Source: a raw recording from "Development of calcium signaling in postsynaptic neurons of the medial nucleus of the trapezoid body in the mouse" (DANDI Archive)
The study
The medial nucleus of the trapezoid body (MNTB) is an auditory brainstem relay of glycinergic neurons, each driven by a giant glutamatergic synapse, the calyx of Held. The authors image calcium in slices from mice aged one day to three weeks, spanning hearing onset (about day 12), while giving transmitter receptor agonists or electrical stimulus trains, to ask how calcium signalling changes with age.

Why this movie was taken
It is one recording of many, not chosen for what it shows. Slice from a female mouse, postnatal day 7; DHPG, an agonist of group I metabotropic glutamate receptors, is applied, but time and dose are not stored. Widefield GCaMP fluorescence (brighter when calcium rises). Left: fluorescence at fixed contrast, not bleach-corrected. Right: dF/F against each pixel's first 40 s, smoothed, roughly corrected for bleaching, no background subtraction; dark grey is no change, black -12.5%, white +37.5%. Every second raw frame is shown, about 6 s apart, 0 to 594.9 s; pixels binned 4x4; scale not recorded. Motion is not corrected: paired light and dark edges suggest movement, slowly darkening cells may be bleaching, and bands or uniform shifts may be optical. The view may be rotated or mirrored.

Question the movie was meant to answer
Does calcium in MNTB cells change during the DHPG recording at this age and, if so, when, in which cells and with what time course?

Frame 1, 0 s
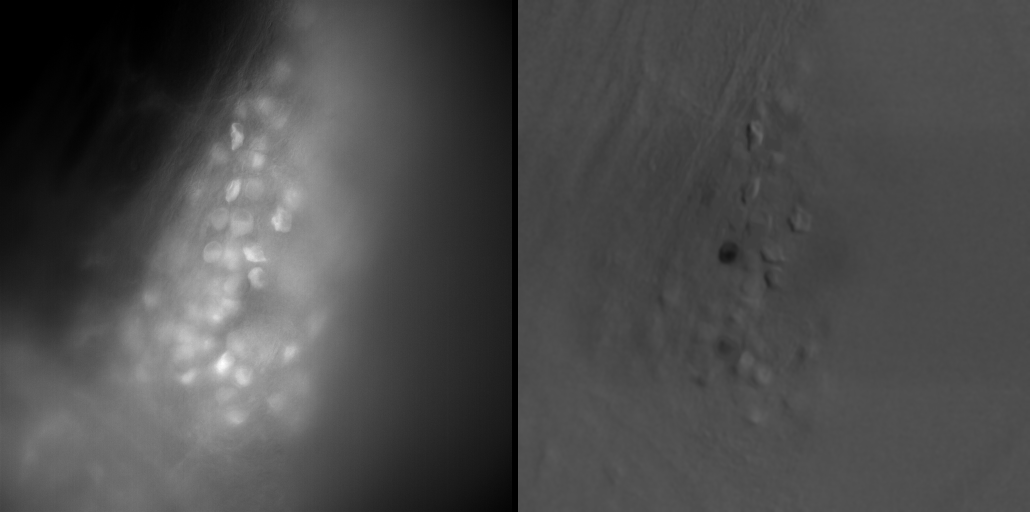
The MNTB's principal neurons are glycinergic cells that turn excitation from the opposite ear into fast inhibition for sound-localisation circuits. Each is normally driven by one calyx of Held, whose glutamate opens AMPA and NMDA receptors; the resulting spikes admit calcium through voltage-gated channels. At postnatal day 7, before hearing onset, the calyx is already large but still maturing, and in vivo the pathway carries bursts generated spontaneously in the cochlea, an input the slice has lost. DHPG bypasses the synapse: group I receptors (mGluR1/5) typically act through Gq and phospholipase C to make IP3, which releases calcium from the endoplasmic reticulum, and they can also depolarise the cell to bring calcium in.

The nucleus appears as an elongated cluster of rounded GCaMP-filled somata, with fine fibres, probably axon bundles, running along one flank. Their resting brightness varies, which may reflect expression or focal depth as much as calcium. Most cells sit near their own baseline, and their paired light and dark rims indicate slight tissue movement. One round soma in mid-nucleus is uniformly well below its 40 s average, and another nearer the brighter end is weakly so. Their calcium is therefore probably about to rise within the baseline window, perhaps spontaneously, though an early drug effect cannot be excluded.

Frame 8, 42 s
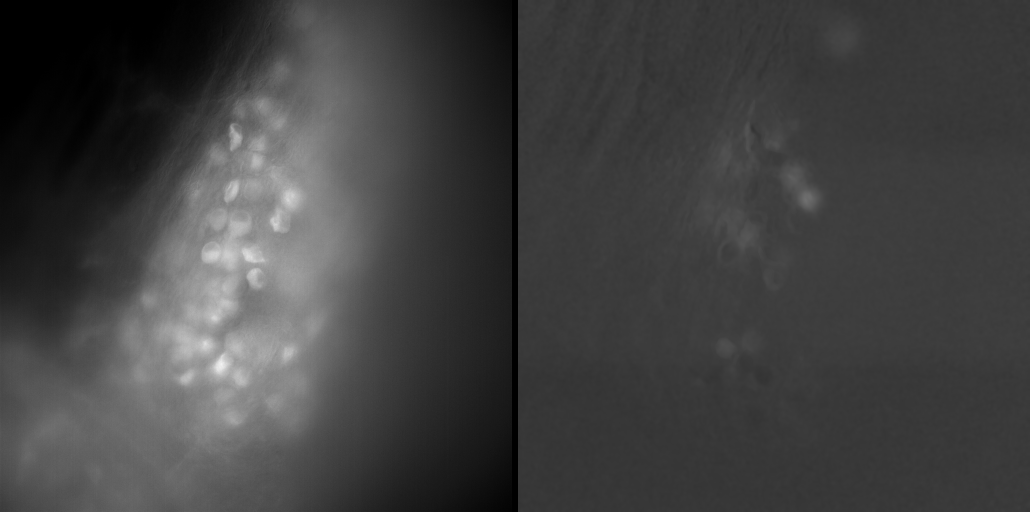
Individual MNTB cells are raising their calcium one after another rather than together. The mid-nucleus soma flagged earlier rises between 6 and 12 s, then stays brighter than at the start. The second flagged soma follows between 12 and 24 s and also holds, with a weaker neighbour joining by 42 s. From 30 s, two adjacent cells on the flank opposite the fibres climb in turn, the second still brightening at 42 s, while a hazy mid-nucleus patch and a blurred spot beyond the narrow end probably reflect deeper cells or neuropil.

Rises that last tens of seconds outlive the calcium transient of a single spike. They suggest store release with continued entry, or sustained firing. Staggered onsets could reflect DHPG arriving gradually and cells differing in receptor or store content, but spontaneous activity fits too. Because the early risers lifted their own baseline, dF/F understates their responses. Most somata remain near baseline.

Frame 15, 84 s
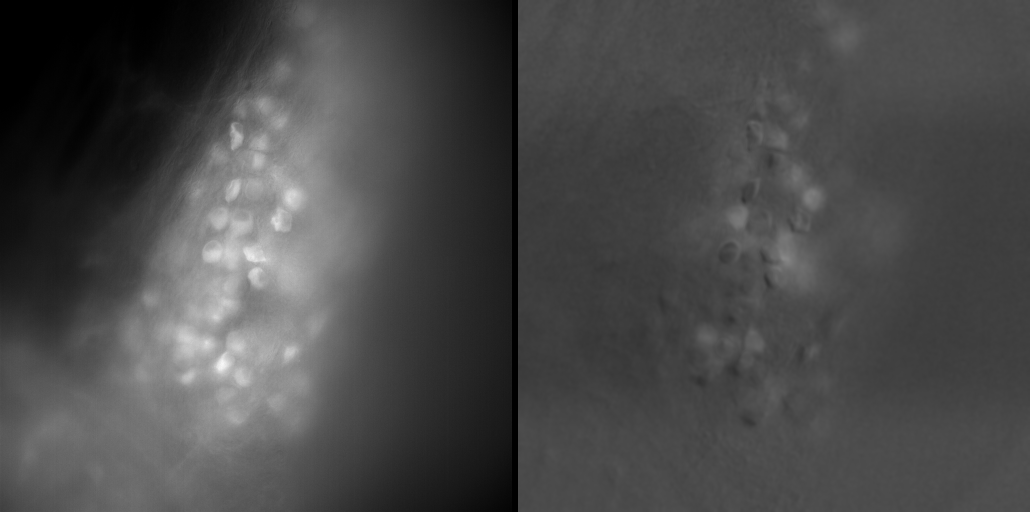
MNTB cells keep joining one at a time, and most of those recruited hold their calcium up. A soma on the fibre side of mid-nucleus rises mainly between 48 and 60 s and is still high at 84 s. Near the brighter end, the weak neighbour strengthens and another cell joins by 60 s. The two earliest risers, in mid-nucleus and near the brighter end, ease but still keep roughly 70% of their rise over their surroundings at about 80 s; dF/F makes them look back at baseline because their own rises lifted it. Of the flank pair, the later riser remains bright.

From 72 s a mid-nucleus signal near the opposite flank broadens into a soft-edged patch. This probably reflects deeper somata, neuropil or, if they express GCaMP, astrocytes; blur prevents choosing.

Plateaus of 30 s or more fit continuing mGluR1/5 drive, with store release sustained by calcium entry, but spontaneous activity remains possible without a known application time. The scattered order argues against a single wave across the nucleus. Tissue shifts at 84 s, so its new paired edges are not calcium changes.

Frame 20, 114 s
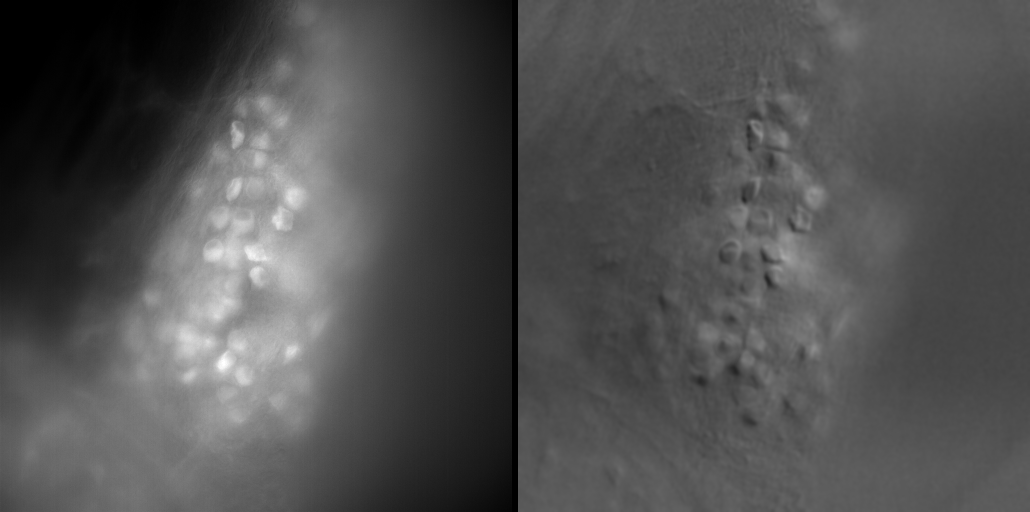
The first MNTB responders are now slowly easing, while a more diffuse signal builds across the nucleus. Relative to its surroundings, the fibre-side soma in mid-nucleus, high since about 54 s, still keeps more than half of its rise at 114 s, and the later riser of the flank pair keeps about three quarters. One cell near the brighter end declines by about half, while another barely changes. No new soma clearly joins.

From about 80 s the nucleus as a whole brightens by roughly 10%, most strongly around the soft-edged mid-nucleus patch and toward the brighter end, and much less far from the cells. Such a nucleus-centred glow could be calcium in neuropil, deeper somata or glia, though the slice is shifting and focus may contribute. It also lifts the background, so the somata look closer to baseline than they are.

Declines over tens of seconds are slower than GCaMP's usual off-kinetics, so calcium is probably falling slowly as pumps, exchangers and store reuptake gain on release and entry. Waning receptor signalling, partly emptied stores or reduced firing could each tip that balance.

Tissue displacement leaves one small apparent late riser near the brighter end uncertain.

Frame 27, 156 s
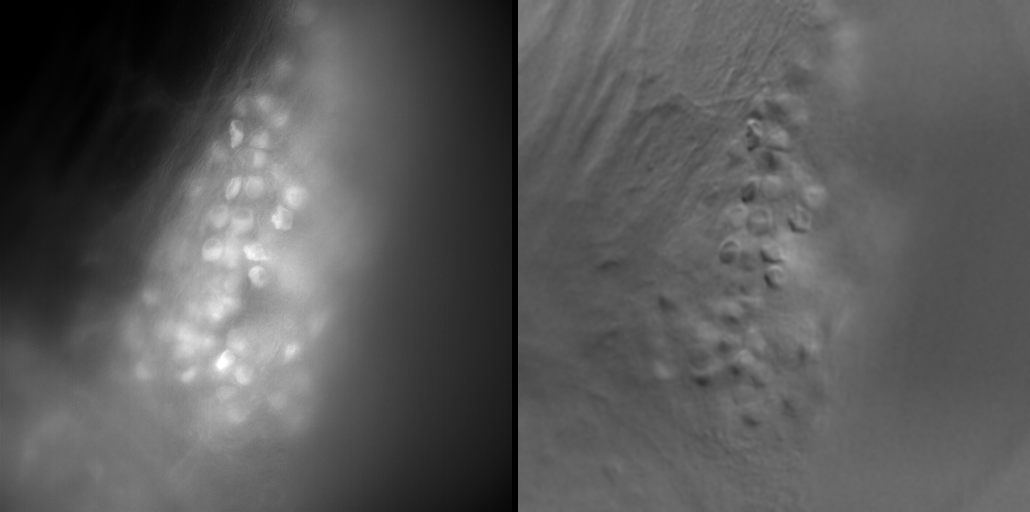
The earlier responders keep easing towards rest while two other MNTB cells begin to rise, so the nucleus still responds cell by cell. The later riser of the flank pair continues its slow decline and keeps about half of its peak rise over its surroundings. The raised somata near the brighter end also fade, as does the small late riser there that was left uncertain. The soft-edged mid-nucleus patch persists. From about 150 s, a round soma towards the narrow end, beside a brighter neighbour, lifts as a whole, and another lifts weakly on the fibre-side flank near the brighter end. Their filled profiles favour calcium over displacement, but so short a rise cannot show whether they will hold.

Recruitment has therefore only paused. Fresh onsets during others' decline suggest each cell runs its own release-and-recovery cycle, probably set by store content, receptor density or firing. Spontaneous activity explains this as well as DHPG, since no synchronous onset of somata marks drug arrival. The stripes strengthening along the fibres from 120 s are paired light and dark, so they probably reflect tissue shift, not axonal calcium.

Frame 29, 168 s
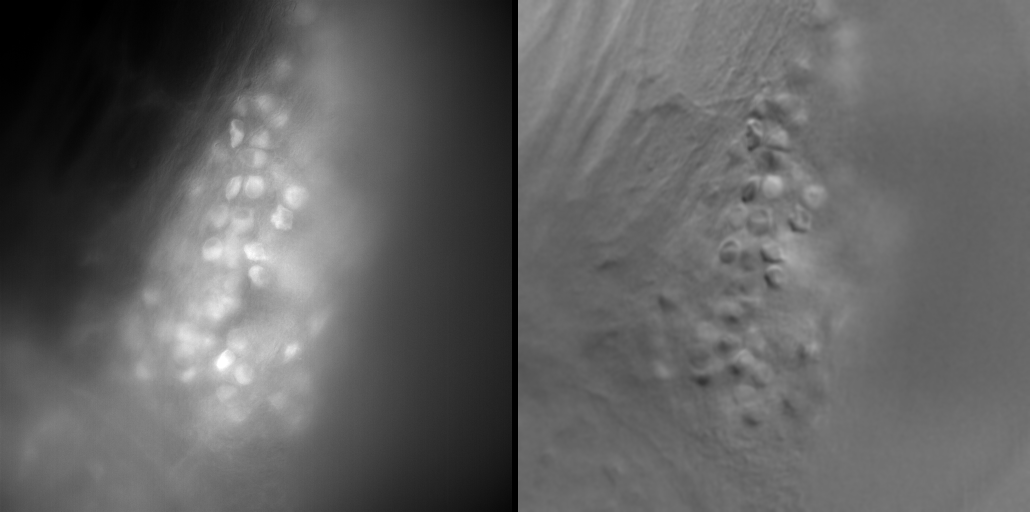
One MNTB principal neuron, probably, is now driving its calcium up strongly while its neighbours stay near rest. The round soma towards the narrow end that had just begun to lift brightens again by 162 s and reaches its peak by about 168 s, filling its whole profile, so this is a calcium rise and not displacement. The adjoining cell does not rise with it, which argues against local spread through shared transmitter or coupling and for a trigger within this cell or its own input.

A climb over about 20 s is slower than GCaMP's response to a brief spike burst. It suggests calcium accumulating through store release, prolonged firing or both. mGluR1/5 recruitment and spontaneous activity both remain possible.

The other new riser, on the fibre-side flank, stays only weakly raised. The flank pair's later riser keeps about half of its peak excess, and the soft mid-nucleus patch persists. From about 150 s extra light also spreads over the whole field. It is proportionally strongest over the dim fibres and the tissue farthest from the cells, so it is not calcium in the nucleus; a change in the bath solution or its optics is one possible cause.

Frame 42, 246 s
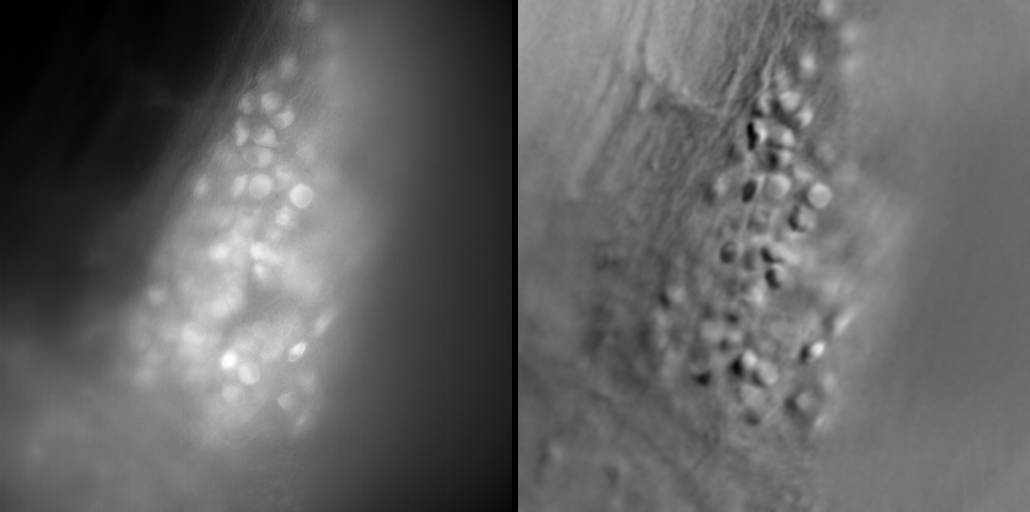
Two MNTB cells now run separate calcium transients, without the nucleus as a whole joining them. The soma towards the narrow end is at its peak until about 180 s and then declines steadily, keeping about two thirds of its rise over its surroundings at 246 s. At the brighter end, another soma fills from about 162 s, peaks near 192 s and has lost about half of its rise by 246 s. Their onsets fall about 15 s apart in cells at opposite ends of the nucleus. They could share a trigger such as arriving DHPG, but two cells are too few to tell this from chance.

The slow decays suggest that release or entry tapers while pumps, exchangers and store reuptake clear the load, rather than calcium being held at a plateau.

On the flank opposite the fibres, the pair's later riser becomes a crisp disc between about 192 and 222 s, but followed as it moves it gains nothing over its surroundings. Focus therefore explains its change better than a second response. The light-and-dark pairs at the narrow end, along the fibres and on the spindle-shaped profile near the brighter end are probably displacement. The extra light over the whole field levels off by about 190 s.

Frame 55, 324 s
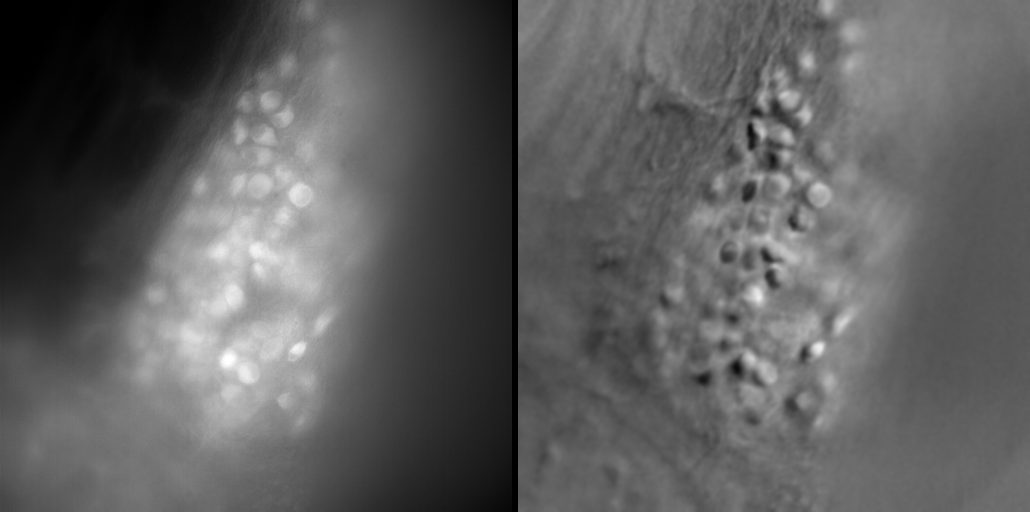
Another MNTB neuron now raises its calcium as the long-active soma towards the narrow end lets its calcium fall, so activity keeps passing between scattered cells. A soma between mid-nucleus and the brighter end, only faintly raised at 246 s, climbs from about 258 to 300 s and then holds. It also stands out as a rounded profile in raw fluorescence. Its filled, brightening shape without a matching dark rim favours calcium. A ramp of tens of seconds suggests accumulation from store release, continuing entry or repeated firing, rather than one burst.

The narrow-end soma continues its gradual decline, with between a third and a half of its peak rise left at 324 s; extrusion and reuptake have been exceeding supply for over two minutes. The disc-shaped soma on the opposite flank stays bright with little change.

From about 270 s, a soft haze also strengthens on the fibre side of mid-nucleus, probably from deeper somata or neuropil. The broad darkening from about 306 s is strongest in cell-poor tissue and dark background. It is the extra light of the previous minutes being withdrawn, not calcium clearance. DHPG and spontaneous activity both remain possible.

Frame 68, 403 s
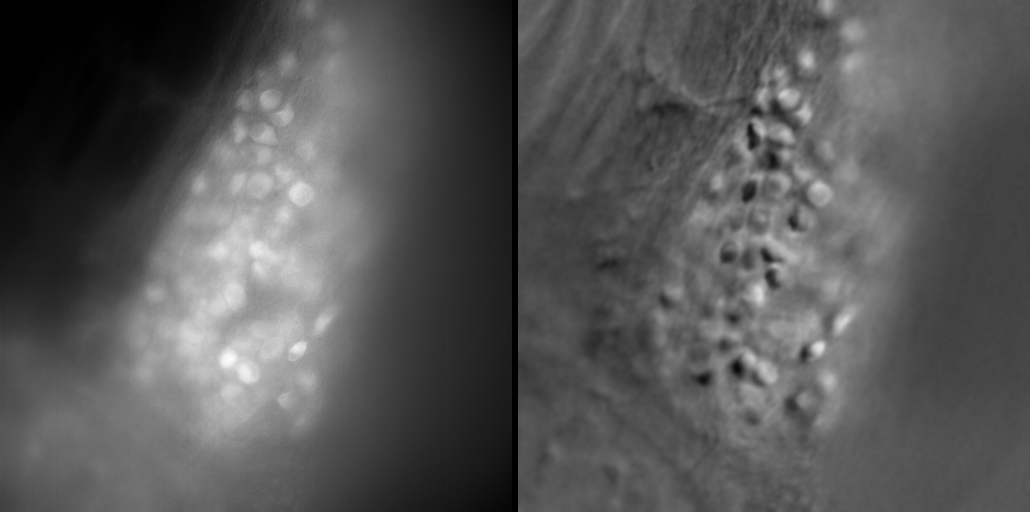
Calcium activity in the MNTB is winding down, with no clear new recruitment. The soma between mid-nucleus and the brighter end stays high until about 330 s, eases slightly to about 361 s, then fades gradually. By 403 s it keeps roughly half of its rise and stands out less in raw fluorescence, so this too was a long transient. Its slow decline suggests that release or entry is waning while pumps, exchangers and store reuptake clear calcium.

The long-active soma towards the narrow end continues down, to between a fifth and a third of its peak rise. The opposite-flank soma stays bright with little change, but its crisp rim leaves focus as an alternative to continuing entry. The fibre-side haze persists.

The fibres and surrounding tissue darken as the extra light that had spread over the field from about 150 to 185 s finishes leaving by about 345 s. Another P7 DHPG recording gained and lost similar cell-free light at nearly the same times, so it may mark a solution change, perhaps the DHPG itself, but nothing here confirms that. Cells ending their responses separately fits independent calcium handling, but does not separate fading DHPG drive from spontaneous activity.

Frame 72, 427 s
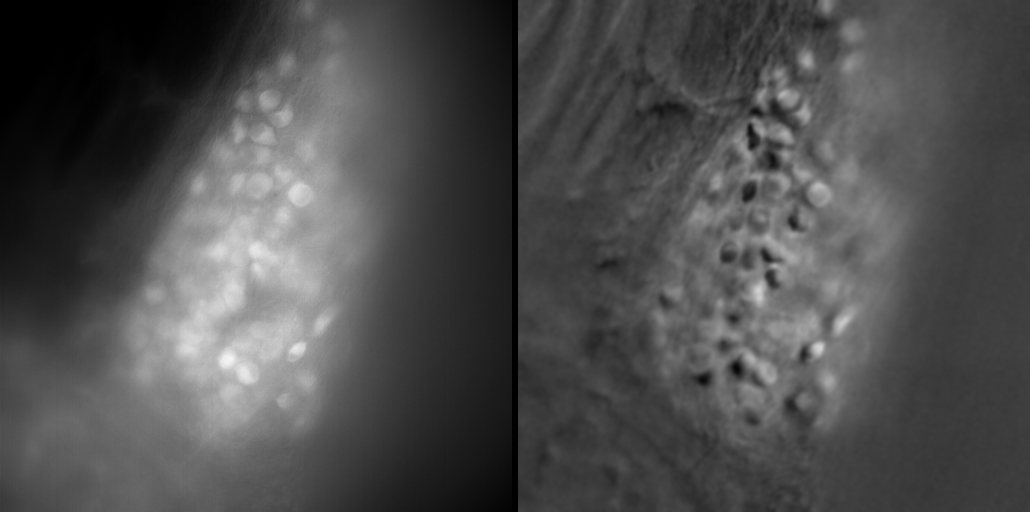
MNTB calcium is in a quiet stretch: no cell clearly starts a new rise between 403 and 427 s, and the remaining raised cells hold or ease only slightly. The soma with the tissue-shift rim on the flank opposite the fibres stays bright. Farther toward the narrow end on that flank, a round soma also remains above its baseline. Its evenly filled profile with no dark partner makes residual calcium more likely there than displacement, though a focus change could contribute. The soft-edged mid-nucleus haze persists too.

If these are calcium signals, slow entry or store release is probably still nearly matching extrusion in those few cells, while most others have finished their transients. The slight dimming by 427 s is shared with tissue outside the nucleus, so it is probably optical or bleaching rather than coordinated calcium clearance. Without a new, synchronous response, this interval gives no sign of DHPG arriving now and cannot show whether it acted earlier.

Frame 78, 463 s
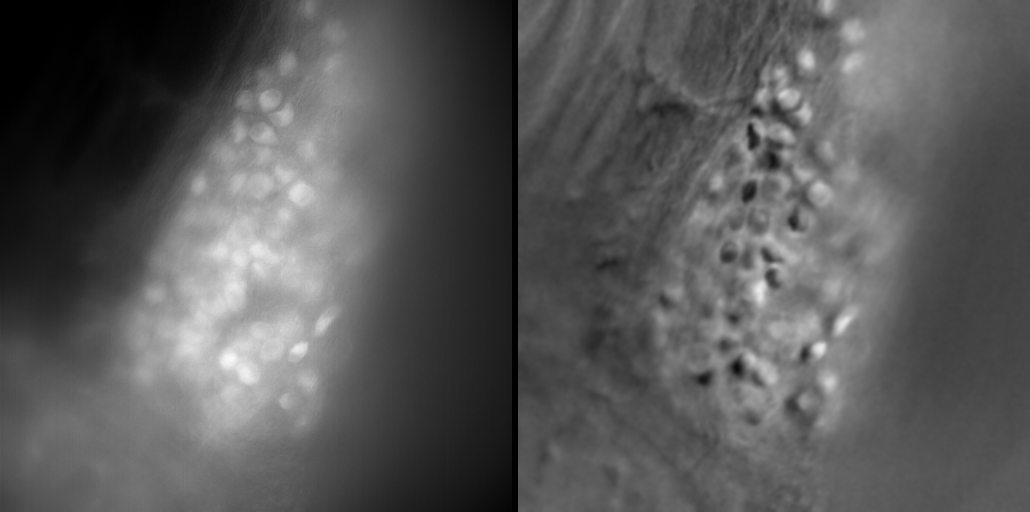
Calcium in the MNTB somata stays in its quiet stretch, with no cell clearly starting a rise between 427 and 463 s. The round soma toward the narrow end, on the flank opposite the fibres, is still bright but eases slightly relative to its surroundings. Its profile also becomes less evenly filled, so part of this may be tissue shift. If it is calcium, the cell is clearing its load very slowly, with residual entry or store release still nearly matching extrusion.

The soma active from about 258 s goes on fading against its surroundings, though the slice shift changes its outline, and the small mid-nucleus spot there looks slightly stronger. The spindle-shaped profile near the brighter end also brightens a little. Neither is a secure new response, because from about 450 s the nucleus begins to brighten diffusely, with less change in tissue beyond it. Focus is shifting at the same time, so this could be either new light from deeper cells and neuropil or an optical change. No coordinated response of the somata marks DHPG action here.

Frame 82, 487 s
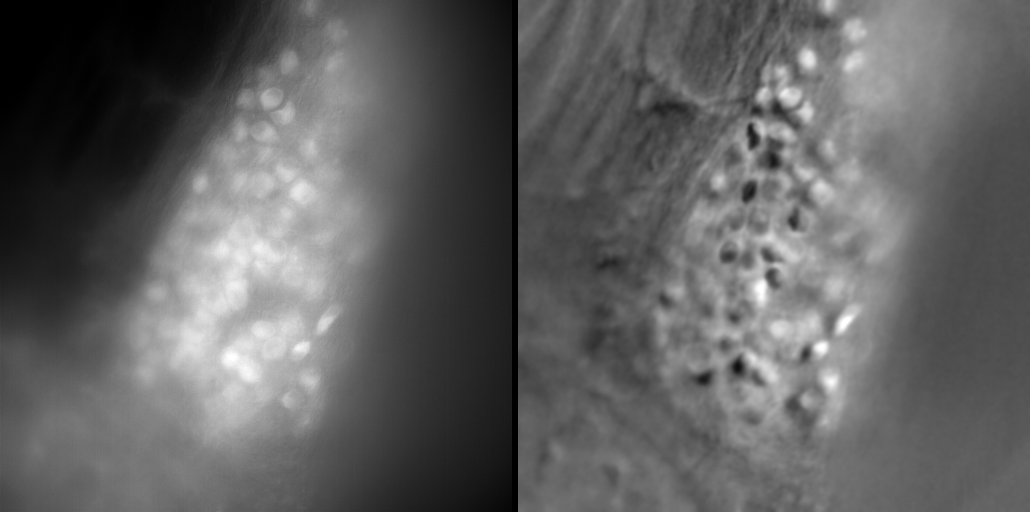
A single MNTB cell probably begins a new calcium rise, ending the quiet stretch locally. Between mid-nucleus and the brighter end, a round soma lifts gradually from 463 to 487 s, its whole profile emerging from the surrounding haze without a matching dark rim. It lies about two soma diameters nearer the brighter end than the cell that rose at 258 to 300 s. That cell remains separately visible and is still fading, so this is a different neuron being recruited. The slow climb suits gradual store release or entry, but a small focus change could contribute.

The nucleus as a whole also brightens through this interval, with the strongest change over the cells and little in the far background. The light is diffuse and most somata gain no contrast within it, so it may come from neuropil or deeper cells. The slice is moving in focus, however, and a nucleus-wide calcium rise cannot be separated from an optical one.

The round soma on the flank opposite the fibres continues to fade relative to its surroundings, though its profile is also distorted by tissue shift. The small mid-nucleus spot, the spindle-shaped profile and the narrow-end somata brighten or sharpen with this drift and are not secure responses.

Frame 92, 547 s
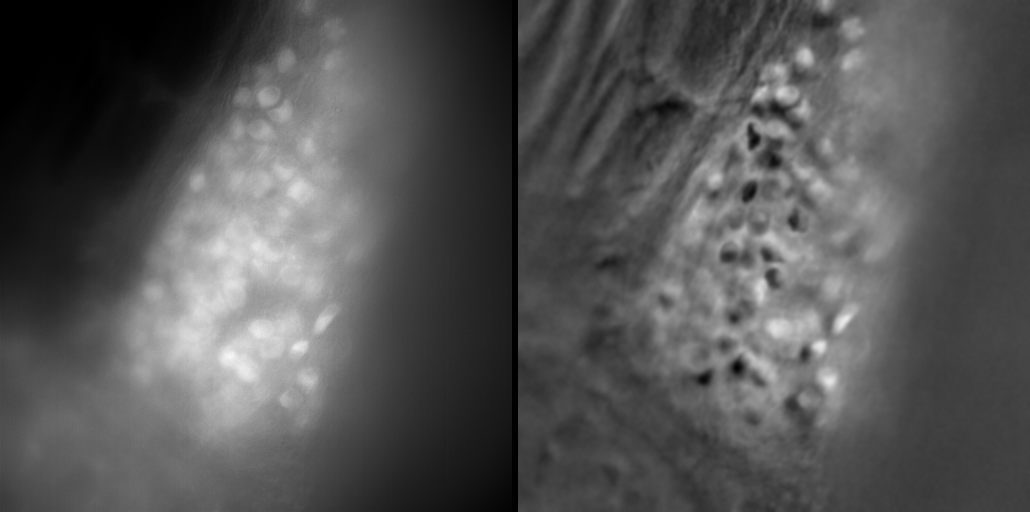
The newly active MNTB soma between mid-nucleus and the brighter end completes its main calcium peak. Its filled profile brightens fastest from 487 to about 498 s, stays high to about 517 s, then fades, clearly by 535 s, with roughly two thirds of its rise left at 547 s. This rise and fall against its own surroundings, while its tissue-shifted neighbours barely change, strengthens the case for calcium over focus. The cell that was active from 258 s, about two soma diameters away, continues fading to near its earlier level. One neuron thus responds as another finishes, with a high phase of about 20 s here against the earlier cell's minute or so. Differences in store content, receptor drive or firing could explain that.

The adjoining soma toward the opposite flank brightens only modestly and stays visible as its partner fades. It may have its own weak rise, though scattered light could contribute.

The diffuse brightening of the nucleus peaks near 510-530 s and falls quickly by 547 s. Its fall extends across neighbouring tissue in closer proportion to brightness, so at least this part is probably optical and may exaggerate the cell's decline. Activity of single somata remains local, with no clear synchronous DHPG response.

